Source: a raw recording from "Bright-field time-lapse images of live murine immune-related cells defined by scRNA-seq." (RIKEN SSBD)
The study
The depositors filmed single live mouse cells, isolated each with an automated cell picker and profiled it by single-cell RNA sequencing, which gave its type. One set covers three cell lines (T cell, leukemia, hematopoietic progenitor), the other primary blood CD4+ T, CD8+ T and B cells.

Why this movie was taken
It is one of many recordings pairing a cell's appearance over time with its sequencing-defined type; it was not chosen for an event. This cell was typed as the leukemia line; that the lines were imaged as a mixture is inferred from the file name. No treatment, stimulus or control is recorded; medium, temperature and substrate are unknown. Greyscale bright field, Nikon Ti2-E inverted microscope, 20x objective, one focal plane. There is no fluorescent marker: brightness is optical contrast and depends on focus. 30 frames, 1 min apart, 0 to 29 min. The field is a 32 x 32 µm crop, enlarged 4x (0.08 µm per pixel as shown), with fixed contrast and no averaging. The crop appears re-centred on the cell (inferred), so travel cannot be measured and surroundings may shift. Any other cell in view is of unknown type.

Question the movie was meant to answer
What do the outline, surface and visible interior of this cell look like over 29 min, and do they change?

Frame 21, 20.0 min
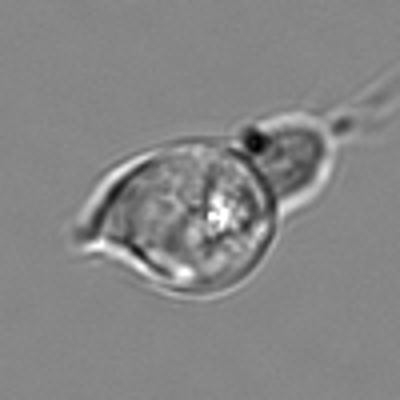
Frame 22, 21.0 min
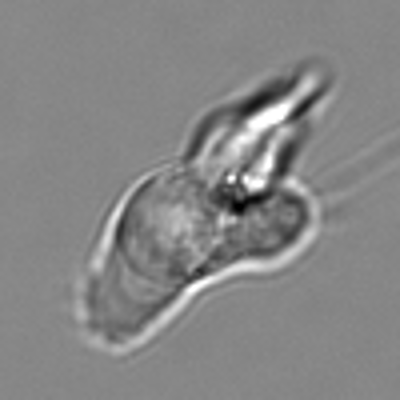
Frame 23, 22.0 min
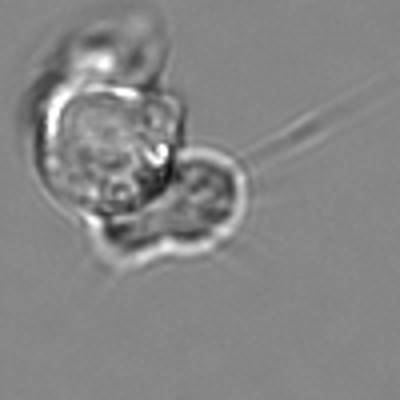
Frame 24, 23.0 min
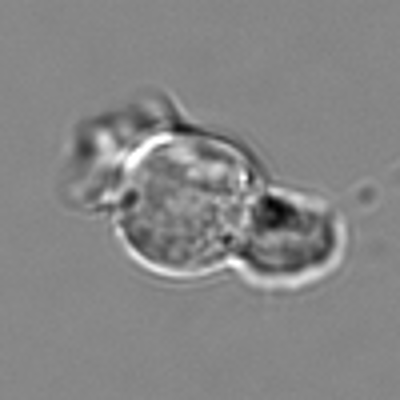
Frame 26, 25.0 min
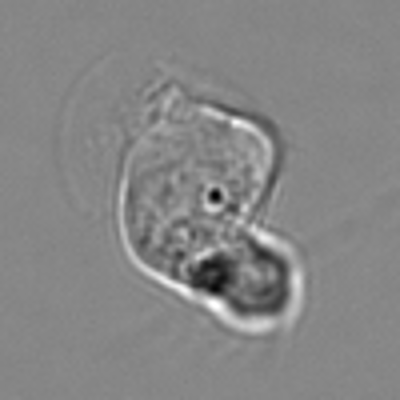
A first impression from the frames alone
A flank fold comes just before a lasting change of axis, not a brief detour. Seen: through 20 min the body mostly lies on one side of the bulb, along the strand's line. At 21 min a pleated fold about 12 µm long rises from the flank by the knob. From 22 min the main body and most new protrusions lie on the fold's side (22, 23, 25-29 min), and the bulb's pole tilts the other way. The strand now leaves the side of the bulb instead of continuing the cell axis. This revises note 17, which called the 22 min swing a brief detour: the part under the body shortened, but the axis never returned to its earlier direction. Inference: the fold may have been a new front that won over the old one, with the old front's blunt lobe lost within the same minute. The fan of fine fibres becomes clear on the side the body left, as expected if that margin peeled away. Known: competing protrusions and front takeover occur in other crawling leukocytes. This is one event in one cell, so the order does not prove cause.

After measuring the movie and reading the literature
Side fold accompanies a crawling leukaemia cell's turn
In one crawling mouse leukaemia cell, a large pleated side fold was seen one minute before the body swung about 70 degrees around its tail and stayed there for the last eight frames, but only one of two such side folds in the movie was followed by a turn, so the fold cannot be called the cause.

The evidence against the causal claim comes first. In this one cell, 1 of 2 clear flank folds was followed by a turn, or 1 of 3 folds if the less certain one at 4 min is counted. The order was demonstrated in 0 of 5 other movies. The test that would settle it, a protrusion marker with seconds-scale 3D imaging in many cells, cannot be run here.

The cell crawls with a rounded tail bulb from which a thin strand runs to the upper right. The first reader's correction of an older note is right: the swing at 22 min was not a brief detour. The bulb-to-body axis lay around 224 deg for 21 frames and around 148 deg for the last eight, with no overlap. The step, about 72 deg, falls between 21 and 22 min. 'Lasting' means those eight frames.

The fold at 21 min is real, about 11 um long and continuous with the flank. It came before most of the swing: with the fold cut out, the axis at 21 min was 200 deg against about 210 the minute before. One-minute sampling leaves the exact onset open.

Several measurements weaken the inference. The fold points backwards, at 48 deg, not along the new axis near 149. A bright fold on the same flank at 15 min was followed by no turn, +3 to +5 deg. The axis swung by about 69 deg at 3-5 min and came back. A random walk from the cell's own steps matches the change in 13-18% of trials. The fibre fan exceeds background clearly only at 27 and 29 min. In its favour, later ruffles lie on the fold's side and the old front lobe is gone one minute later.

In other movies, one leukaemia cell raises folds in most frames while its axis wanders, and another leukaemia cell and a progenitor cell turn without comparable folds seen.

Averaging or projection cannot have made this: single-plane frames, none repeated. Re-centring cannot change a bulb-to-body angle (inference).

I read it as ordinary leukocyte turning. Front takeover, actin and tail anchorage are inferred. No source paper was found. The nearest known work, PMC5614560, links lamellar pseudopods to turns in HL-60 cells; PMC6705860 and PMC10553818 link ruffles or lateral activation to turning. What remains is one fold in an unusual place, before one turn.

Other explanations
1) Fold and turn coincide by chance amid continual ruffling and axis wandering (about 50% that the fold has no specific role; this overlaps with the best explanation). For: the 15 min fold without a turn, the returned 69 deg swing, random-walk p 0.13-0.18, plate3_83's near-constant folds, turns without such folds in plate15_22 and plate16_86. Against: next ruffles lie on the fold's side; the turn follows within one frame.
2) Mechanical pivot (about 15%): the old front lets go and the fold is slack membrane thrown up. For: fold points rearward, body rounded at 20 and 22-23 min. Against: the front lobe is still extended at 21 min, most of the swing comes after the fold, and ruffling on the new side continues. No adhesion readout.
3) Fold is another cell or debris (<3%). Against: continuous with the flank, no separate object afterwards.
4) Crop, splice or processing artefact (<3%). Frames were not averaged or projected and none repeat. Re-centring moves the cell in the window but cannot change a bulb-to-body angle; strand tilts only 15-20 deg while the body turns about 72. A single focal plane and 1 min sampling can hide or misplace folds, and the file's end limits 'lasting'. Crop clipping affects some masks; the manual trace agrees.
5) Brief detour at 22 min: rejected for the axis within the 8 frames left.

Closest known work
Nearest: PMC5614560 (opened). HL-60 cells make free-standing lamellar sheets and rosettes; turns coincide with a large rise in pseudopod dynamics and Arp2/3 inhibition more than halves turning. Same: sheet-like folds around a turn in a leukocyte line. Differs: human HL-60, 3D light-sheet, many turns, inhibitor; passages read do not describe a fold beside a tethered tail.
PMC6705860 (opened): in microglia, biased peripheral ruffles at the leading edge appear to set the direction of a turn. Differs: about 6 s ruffles, leading edge.
PMC10553818 (opened): PI3K activation at one lateral edge makes HL-60 cells turn and persist; opposed sites resolve to one winner; the rear responds less. Differs: optogenetic.
PMC8595366 (opened): a stimulated rear competes with the old front in channels; strongly polarised rears are refractory. Differs: imposed 1D reversal.
PMC7265309 (abstract only): dendritic cells retract competing protrusions.
LEFT AS NEW: only the position of this single fold, by the neck of a tail bulb, one frame before a turn; one event in one cell.

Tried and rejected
Tests the claim needs. (a) Axis trace before and after: run, step real, but an equal swing that returned exists. (b) Do flank folds predict turns? Run on this movie: 1 of 2, too few for a rate. (c) Do folds in other cells predict turns? Not scored blind or event by event; no support in 5 movies. (d) Uncropped frames: not available. (e) Actin or PI3K/Rac reporter and seconds-scale 3D imaging: cannot be run.
Corrected: my first filing said the axis had already turned about 20 deg in the fold frame. With the fold cut out the shift is about 10 deg from 20 min, near measurement error and prior drift.
Limits: bulb, fold and ruffle points were marked by hand, unblinded. Strand fits fail in some frames. Plate3_83's knob detector may pick other dark bodies (28-29 min), and plate16_86 angles are unreliable at 0-2 and 27-29 min. Interior contrast does not isolate folds. 3-frame windows with a change of at least 40 deg are centred at 3, 4, 7 and 20-23 min, so large changes occur in two separate periods, not one.

